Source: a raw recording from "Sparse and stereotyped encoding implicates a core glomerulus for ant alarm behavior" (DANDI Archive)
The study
The authors image odour-evoked calcium in the antennal lobe, the brain's first smell centre, of living clonal raider ants (Ooceraea biroi), to ask how alarm pheromones are represented across glomeruli and how alike this is between individuals.

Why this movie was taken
It is one of many recordings in which ants receive an alarm pheromone, a general odorant or paraffin oil (negative control). Here a worker 98-104 days into adulthood received 0.75% 4-methyl-3-hexanol, an alarm pheromone, from 2.3 to 7.3 s. GCaMP6s (ObirOrco-QF2, 15xQUAS-GCaMP6s) in olfactory sensory neuron axons brightens as calcium rises. Two-photon imaging of the right lobe; up is lateral, right anterior, though the picture may be rotated or mirrored. Left: fluorescence, dim planes brightened. Right: largest dF/F among planes against the first two volumes, black 0% or less to white +150%; falls are not shown. Maximum projection of 8 of 33 planes (35-140 µm deep, 15 µm apart), so depth is lost. 40 volumes, about 1.2 s apart, 0-47.18 s; 0.385 µm per pixel. Sideways shifts were corrected, but not depth drift or bleaching; movement can cause speckle, patches or bright edges at right.

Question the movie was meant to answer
Does calcium change in the antennal lobe around the odour pulse, and if so where, when and for how long?

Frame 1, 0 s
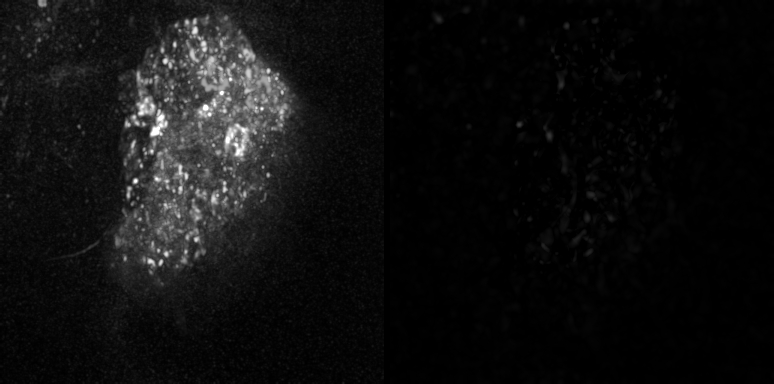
The antennal lobe is at rest, about two seconds before the alarm pheromone arrives. Olfactory sensory neurons in the antenna send their axons here, and in insects generally, axons sharing a receptor converge on the same glomerulus, where they synapse onto projection neurons and local interneurons. Clonal raider ants have about 500 glomeruli (PMC11265976), so an odour can be encoded by which ones become active. GCaMP6s sits only in the axons of Orco-expressing neurons, so the signal reports calcium entering sensory terminals as spikes arrive, the lobe's input rather than its output.

Resting GCaMP6s fluorescence outlines a compact neuropil packed with bright puncta, probably axon varicosities or terminal clusters, and one brighter rounded patch, about 10-14 µm across, in the anterior half midway between the lateral and medial ends, which could be a single glomerulus. Brightness here mixes indicator level, axon density and resting calcium, so it does not by itself mark active neurons. The dF/F map holds only faint, scattered flecks with no glomerulus-shaped signal; because this volume is half of its own baseline, that near-zero map is largely expected and the flecks fit noise or slight movement. 4-methyl-3-hexanol will now test whether calcium rises broadly or in a few glomeruli, and whether it outlasts the pulse.

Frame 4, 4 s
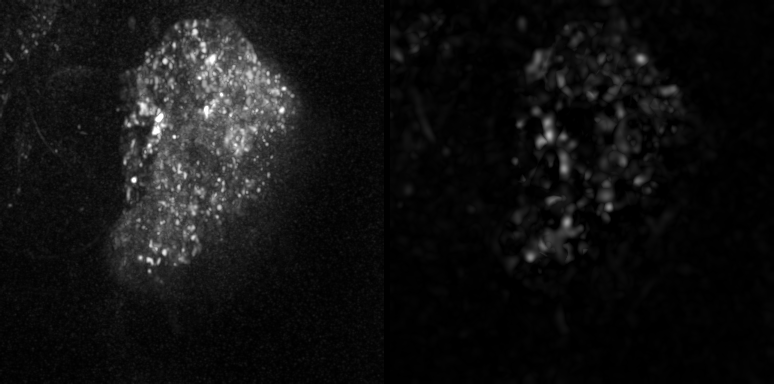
The antennal lobe departs from its baseline as the 4-methyl-3-hexanol pulse begins, but sensory input and tissue movement cannot yet be separated. In the dF/F map, many small patches rise from about 2 s and strengthen by 4 s, most clearly along the lobe's probable posterior border and at its probable medial end. Odour-driven spikes opening calcium channels in sensory terminals would fit this timing and build-up.

The anatomy argues for caution. The bright rounded patch dims, a fine process beside the lobe fades while other fine fibres appear outside it, and weak dF/F flecks also lie beyond the lobe. A depth shift, perhaps the ant moving in response to the odour, would explain these together. These are also the first volumes outside the baseline, so some of the apparent step is expected. No patch yet stands out as a convincing whole glomerulus; a real response should keep its place and decay after the odour ends.

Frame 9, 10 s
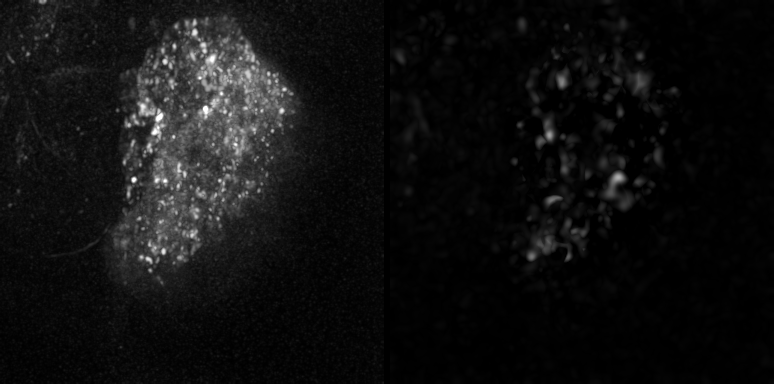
One patch of sensory terminals, on the anterior side of the lobe's medial half, now behaves more like an odour response than anything earlier. It emerges in the dF/F map at about 7 s, near the end of the pulse, and keeps its place through 10 s. At roughly 10 by 8 µm, it could be a single glomerulus or part of one. Axons sharing one receptor would load calcium together, and GCaMP6s, which decays slowly, could carry the signal past odour offset. Fluorescence at the patch also recovers by several percent relative to the whole lobe, so the map is not its only support.

The delay of nearly 5 s after the recorded onset is long for direct receptor drive. In another trial of this odour in this ant, however, a patch of similar shape rises in the same place at about 8 s, and another ant given it brightens a similarly placed patch from 6-8 s. The odour therefore probably reaches the antenna late. Elsewhere, the posterior patches weaken after 5 s, while the medial-end signal drops at 5 s, returns from 6 to 8 s and breaks up by 10 s. Meanwhile the bright rounded patch dims further and a fibre outside the lobe comes and goes, so shifting depth probably explains much of this flicker. The lobe shows no broad, sustained activation.

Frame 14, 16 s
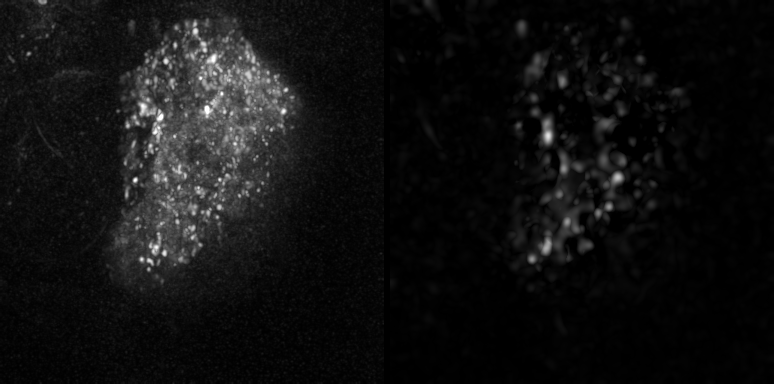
The candidate glomerulus on the anterior side of the lobe's medial half stays raised after the recorded odour offset, and its time course fits a delayed but otherwise simple sensory response. Its patch of terminals holds its place, spreads to about 15 by 11 µm and peaks at 12-13 s, then loses most of its broad body within one volume, leaving a small bright spot by 15-16 s. Raw fluorescence there rises about 18% relative to the whole lobe from 4-6 s to 12-13 s, among the largest gains in the lobe, and then falls back. Slow GCaMP6s decay cannot explain growth 5-6 s after offset, but a five-second pulse reaching the antenna several seconds late could. In another trial of this odour in this ant, a patch of the same shape rises at about 8 s and loses its body at about 14 s.

Tissue movement probably shapes the signal too. As the patch collapses, a spot near the posterior border strengthens, scattered patches spread through the medial half, and a fibre outside the lobe brightens while the one beside the medial end is lost, so the speed of the collapse need not be calcium clearance alone. Yet the patch is also visible at 11 s, when the lobe looks close to its resting state. The medial-end signal persists in changing shapes, but no second patch behaves like a stable glomerulus.

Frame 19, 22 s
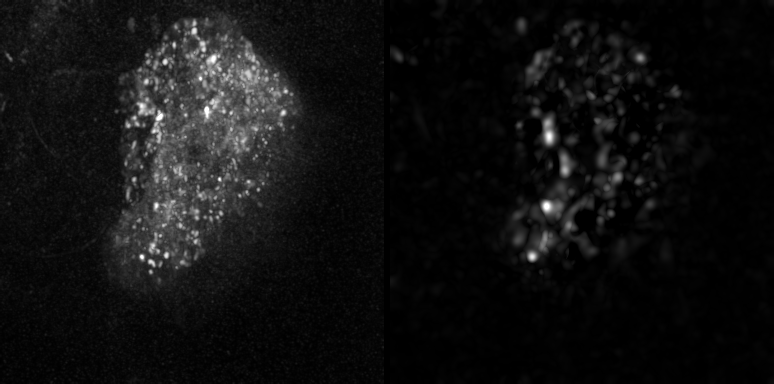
The sensory terminals show no new odour response 9-15 s after offset, and this interval strengthens the case for tissue movement. The posterior-border signal, with many others, nearly vanishes from the dF/F map at 17 s and returns in the same place by 18 s. Slow GCaMP6s decay makes such a one-volume loss and recovery hard to explain by calcium. As it vanishes, the curved fibre beside the medial end reappears, as if the tissue briefly moved back toward its baseline depth. The match is imperfect, since that fibre also returns at 19 s while the posterior signal stays strong.

One small spot on the anterior side of the medial half, possibly the candidate glomerulus's remnant, dims only slightly at 17 s and then holds through 22 s. Lingering calcium should have kept decaying, so a lasting displacement is at least as likely. A compact spot nearer the medial end appears at 21 s and strengthens at 22 s, beside an enlarging dark gap; displacement or spontaneous firing seems likelier than delayed odour drive.

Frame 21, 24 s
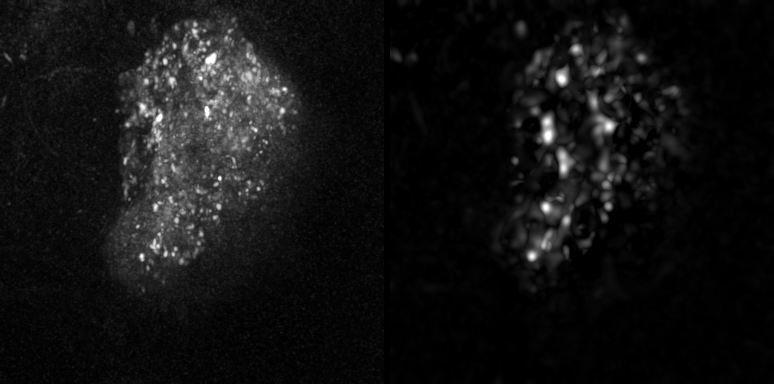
The sensory terminals show a scattered rise in signal 15-17 s after the odour ended, too late and too patchy to read as direct drive by 4-methyl-3-hexanol. A compact patch on the posterior side of the lobe's lateral half, already present at 4-10 s and 16-21 s but nearly lost at 22 s, returns within one volume at 23 s and strengthens at 24 s, while another near the lobe's centre strengthens alongside it. The posterior-border terminals instead dim at 23 s and recover in the same place at 24 s, repeating their earlier quick loss and return.

Tissue movement remains the likeliest cause, because puncta at the medial end also rearrange and fainter patches spread through much of the lobe. The patches do not all change in step, so the tissue may be tilting or deforming, although spontaneous firing in a few axon groups cannot be excluded. The compact spot near the medial end holds its place, but the dark gap beside it partly fills, suggesting the gap too reflected shifting tissue. The candidate glomerulus does not regain its broad body.

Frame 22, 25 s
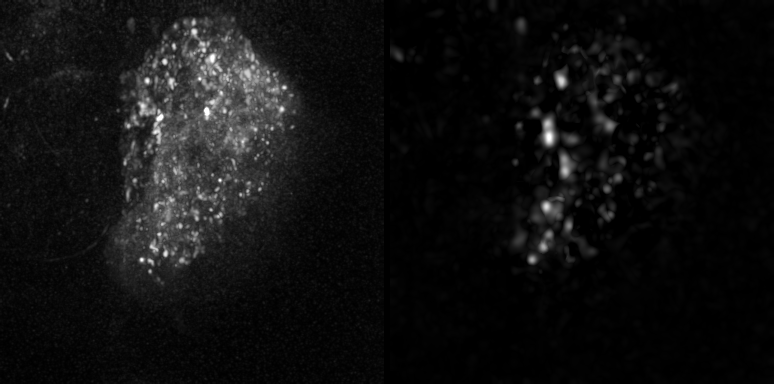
The sensory terminals lose most of the scattered signal that rose at 23-24 s, so that rise was brief and does not look like a delayed response to 4-methyl-3-hexanol. Within one volume the patch near the lobe's centre dims markedly and many small patches across the anterior and lateral neuropil fade. Calcium clearance read through slow GCaMP6s would probably take longer and would not be expected in so many axon groups at once. The curved fibre beside the medial end also reappears, which fits part of the tissue moving back toward its baseline depth.

The posterior-border terminals hold their signal, and the compact posterior patch in the lateral half and the spot near the medial end persist, somewhat dimmer. Because the border signal stays while the fibre returns, as at 19 s, a uniform depth shift cannot explain everything. Uneven deformation is likelier, since bright puncta there lie beside a dark gap, where small displacements would give large dF/F; ongoing firing remains possible.

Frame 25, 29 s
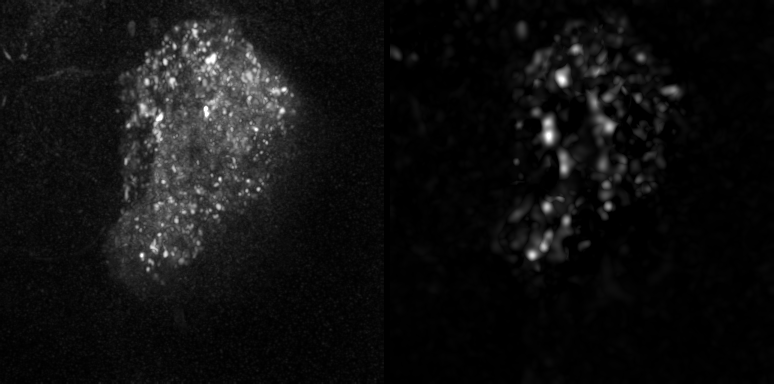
The sensory terminals are now flickering between two states, 20-22 s after the odour ended, which points to moving tissue more than to 4-methyl-3-hexanol. Scattered patches across the lobe rise at 27 s, dim at 28 s and rise again at 29 s. The patch near the lobe's centre and the compact posterior patch in the lateral half follow this cycle and return to the same places. Slow GCaMP6s decay should smooth calcium swings this fast, especially across so many axon groups. A preparation rocking between two positions, perhaps through muscle or haemolymph pulsation, would explain the repeat. The curved fibre beside the medial end, nearly lost at 29 s, supports a shift in depth.

The posterior-border terminals stay bright throughout, probably because a lasting displacement persists beneath the rocking, although sustained firing there remains possible. A spot at the anterior edge strengthens at 29 s along with puncta there, but one volume cannot make it a response. The candidate glomerulus does not regain its broad body.

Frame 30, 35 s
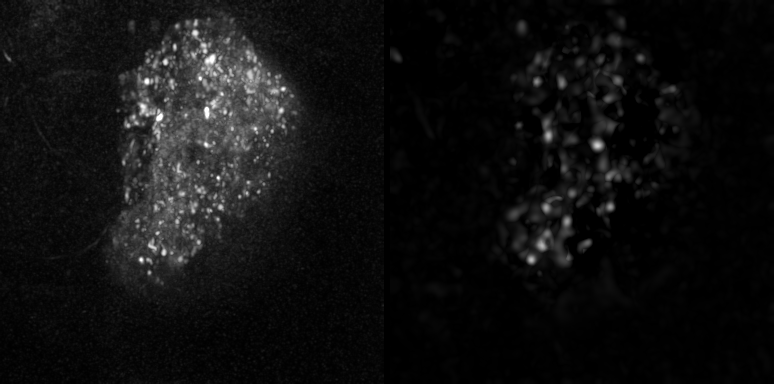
The sensory terminals end this interval with an abrupt fall in their most persistent signal, nearly 28 s after the odour ended. The posterior-border terminals stay bright through 34 s, then lose a little over half of their dF/F within one volume, while the elongated patch just medial to them loses about 70%. The compact posterior patch in the lateral half, which already faded to about a third at 30 s and recovered at 31 s, falls with them. Such a drop across several axon groups is probably too abrupt for GCaMP6s reporting calcium clearance, and it resembles the more complete loss at 17 s. The curved fibre beside the medial end is again visible at 35 s, which supports a return toward the baseline depth, although it also showed faintly at 33 s while the border signal stayed high.

The tissue does not fully reset: a compact spot near the lobe's centre appears at 34 s and strengthens as its neighbours fade, and patches remain across the medial end. Uneven deformation could do this; spontaneous firing in one axon group is possible. The anterior-edge spot flickers, so its 29 s rise was not a lasting response.

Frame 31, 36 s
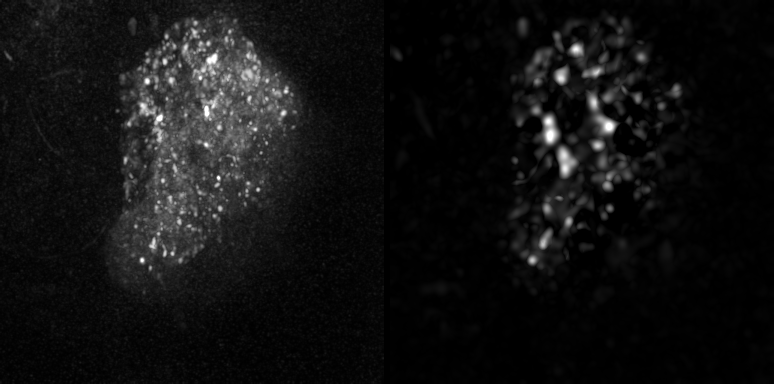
The sensory terminals regain in one volume much of the signal they lost at 35 s, about 29 s after 4-methyl-3-hexanol ended, so that loss was not lasting calcium clearance. The posterior-border terminals and the compact posterior patch in the lateral half return to their earlier places, and patches near the lobe's centre and toward its lateral end brighten with them. The curved fibre beside the medial end fades again, and many medial-end patches weaken. This opposite change fits tissue rocking or tilting back to its displaced position better than renewed odour drive.

The compact central spot that stood out at 35 s keeps its strength, but the older central patch just beside it, bordering a dark area, returns brighter and outshines it. The elongated patch just medial to the posterior-border signal, present since about 18 s and nearly lost at 35 s, also comes back stronger and broader than before. Because these patches return to known places together, moving tissue explains them better than new firing, although GCaMP6s can rise this fast and added firing there remains possible.

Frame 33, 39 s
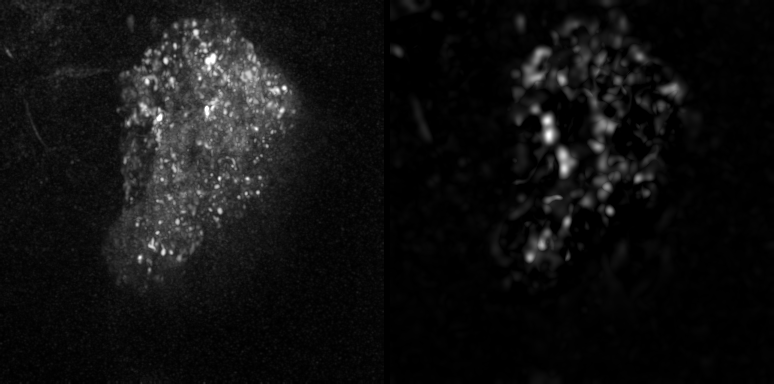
The sensory terminals settle into a mixed pattern about 31 s after the odour ended, with no sign of renewed drive by 4-methyl-3-hexanol. The posterior-border terminals and the elongated patch just medial to them hold their places and most of their strength through 38 and 39 s. Their joint persistence fits tissue resting in its displaced position, although sustained firing remains possible.

Elsewhere the signal is exchanged. The bright patch near the lobe's centre and the compact posterior patch in the lateral half dim at 38 s, while terminals at the anterior edge and the posterior-lateral corner strengthen by 39 s. Two fibres outside the posterior border also sharpen, and a rounded outline, possibly a glomerulus, becomes clearer near the medial end. Fibres and neuropil changing together probably reflect another uneven shift in depth. The candidate glomerulus still does not recover its broad body.

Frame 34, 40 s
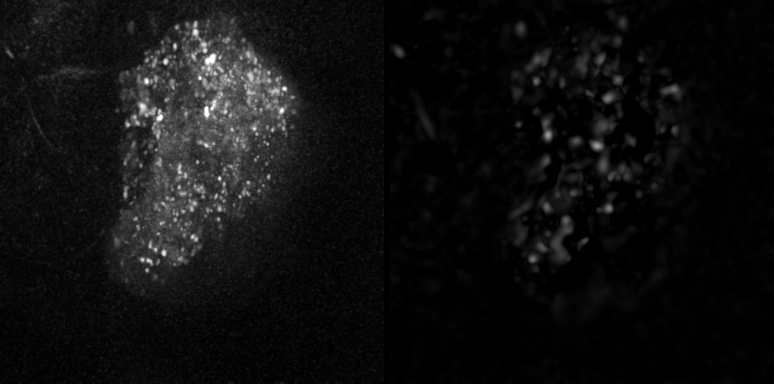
The sensory terminals lose much of their strongest signal within one volume, about 33 s after the odour ended, in a third abrupt drop like those at 17 and 35 s. The posterior-border terminals keep only a reduced spot, the elongated patch just medial to them almost disappears, and terminals at the posterior-lateral corner and anterior edge dim. GCaMP6s would probably not report calcium clearance this quickly in so many axon groups, so the joint persistence at 38-39 s now looks more like a held tissue position than sustained firing.

The lobe itself changes with the loss: the rounded outline near the medial end dissolves among different puncta, and a fibre outside the posterior border becomes clearer. A compact patch near the lobe's centre holds its signal while a curved patch grows at the medial end, so the tissue is probably deforming unevenly rather than simply returning to baseline. Local spontaneous firing remains possible, but nothing suggests a renewed response to 4-methyl-3-hexanol.

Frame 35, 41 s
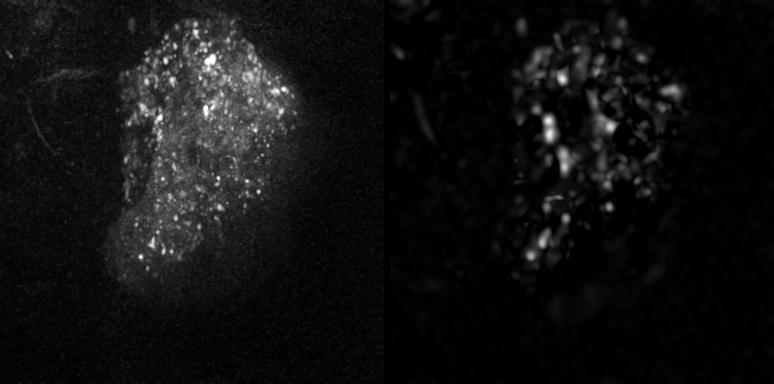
The sensory terminals return in one volume to much of the pattern seen at 36-39 s, about 34 s after 4-methyl-3-hexanol ended, so the 40 s loss was again not lasting calcium clearance. The posterior-border terminals and the elongated patch just medial to them regain strong signal in their former places, and the compact posterior patch in the lateral half returns with them. The compact spot near the lobe's centre, which had held through the 40 s loss, now fades as the patch just beside it brightens again against a dark area.

The fluorescence points to moving tissue: many medial-end puncta drop out, leaving a smoother rounded region, while the dark gap along the posterior border becomes clearer. The curved medial-end patch breaks into small spots in the same step. Spontaneous firing could brighten some axon groups, but a lobe rocking back to a displaced position explains the repeated places and changed anatomy together. No broad odour response appears.

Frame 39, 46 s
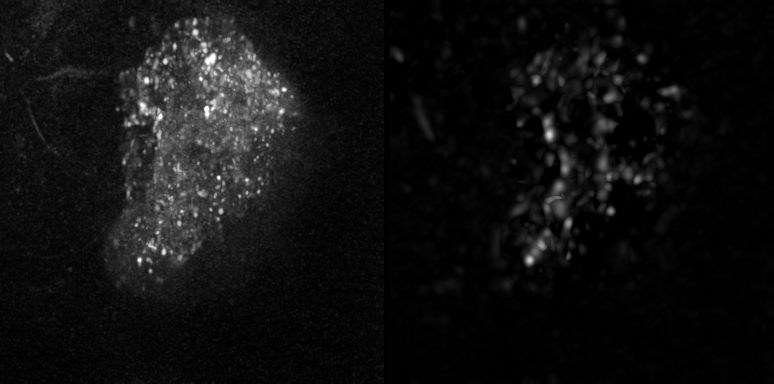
The sensory terminals hold one pattern for about four seconds, then lose much of it within one volume, about 39 s after 4-methyl-3-hexanol ended. The posterior-border terminals, the elongated patch just medial to them and the patch near the lobe's centre stay strong through 45 s, then all dim at 46 s, as in the earlier abrupt drops. A held tissue position followed by a slip explains this better than calcium clearance from many axon groups at once.

The anatomy shifts in the same step: the smoother rounded region at the medial end becomes more speckled with puncta, and a fibre outside the posterior border sharpens. One broad, faint patch in the medial half differs, growing from about 42 s and surviving the drop. Slow spontaneous calcium or uneven drift could cause it, but it begins too late to suggest direct odour drive. As the recording nears its end, the early candidate glomerulus remains the only likely odour response, and it has not recovered its broad body.

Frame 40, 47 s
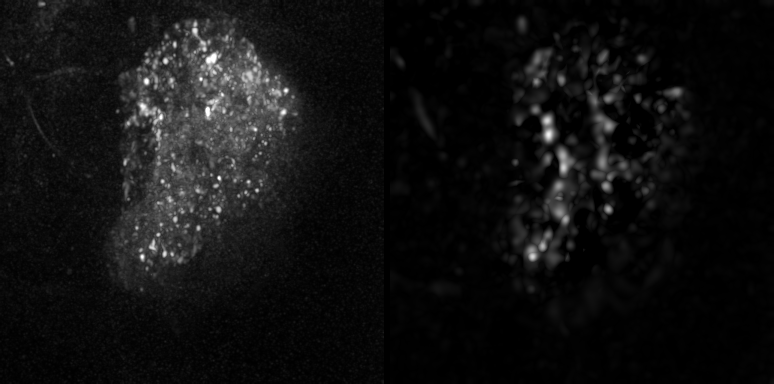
The sensory terminals regain much of their late pattern in the last volume, about 40 s after 4-methyl-3-hexanol ended, so the 46 s loss was again not lasting calcium clearance. The posterior-border terminals, the elongated patch just medial to them and the terminals near the lobe's centre brighten in their former places, while a row of spots on the anterior side fades. The anatomy changes in step: a smoother, rounded outline re-forms at the medial end and the dark posterior gap sharpens, as expected if the lobe rocks back to its displaced position. The broad patch in the medial half persists, and slow calcium or drift could still explain it.

The recording ends with one likely odour response. The candidate glomerulus, raised from about 7 to 13 s, has not recovered its broad body, as expected of terminals driven once by a single pulse. Movement makes its size and decay uncertain, but a similar patch at the same place and time in another trial of this odour in this ant makes chance movement an unlikely sole cause. Movement and the unseen planes could hide other responding glomeruli.

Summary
Olfactory sensory neurons carry odour-driven spikes from the antenna to the antennal lobe, where glomeruli encode odour by which of them become active. GCaMP6s in their axons reports this sensory input, not the lobe's output. At rest (0 s) the neuropil held many bright puncta and one bright rounded patch. Scattered dF/F appeared from about 2 s, around the onset of 4-methyl-3-hexanol, but the rounded patch and nearby fibres faded too, suggesting tissue movement. One patch, about 10 µm long at first, on the anterior side of the medial half, rose at about 7 s, spread to about 15 µm at its peak at 12-13 s and then lost its broad body.

Later, terminals along the posterior border, and at times elsewhere, repeatedly lost and regained signal in the same places, with abrupt drops at 17, 35, 40 and 46 s and returns one volume later. Fibres and puncta often changed with them, and the neuropil looked more like its resting state during the drops. A lobe rocking or deforming between positions explains this better than calcium clearing and returning. The rounded patch had not returned by 47 s.

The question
Probably yes, in one place. The patch raised from about 7 to 13 s (frames at 10 and 16 s) is likely odour-evoked calcium in a single glomerulus. Its raw fluorescence rose about 18% relative to the lobe from 4-6 s to 12-13 s. In another trial of this odour in this ant, a patch of the same shape rose in the same place at about 8 s and lost its body at about 14 s; a 4-methyl-3-heptanol trial in this ant did not show it. Recordings of other ants, given 4-methyl-3-hexanol or 4-methyl-3-heptanone, have a similarly placed patch from about 6-8 s, though whether it is the same glomerulus is unproven. No broad, sustained activation appears between 2 and 10 s, which agrees with the sparse responses reported for two other alarm pheromones in this species (PMC11265976). The strongest signals come later (24, 29, 36-39 and 41-45 s) and probably reflect movement, as the change from 40 to 47 s illustrates. Movement makes the response's size and decay uncertain, and with the unseen planes it could hide others.

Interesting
1. Abrupt dimming of some terminals recurs roughly every 5-7 s from 17 s onward (17, 23, 28-30, 35, 40 and 46 s). Muscle contraction, ventilation or haemolymph pumping could rock the brain. I am fairly confident of movement, but not of a rhythm: different patches took part, and sampling every 1.2 s could alias a faster one. Fast single-plane imaging with a calcium-insensitive label, while filming the body, would test it.

2. The candidate glomerulus responded nearly 5 s after the recorded odour onset and peaked 5-6 s after its offset. Similar delays in other recordings suggest that the pulse reached the antenna several seconds late; lingering odour or prolonged firing could add to this. Confidence is moderate. Measuring odour at the antenna, repeated pulses, paraffin oil trials and depth-registered analysis of single planes would separate them.

3. Fine fibres outside the lobe come and go, including a curved one beyond the posterior border at 40 and 47 s. They could be stray sensory axons or autofluorescent tracheae. Their appearance is clear, but their identity is unknown. Imaging ants without GCaMP6s and tracing fibres in stained brains would tell.

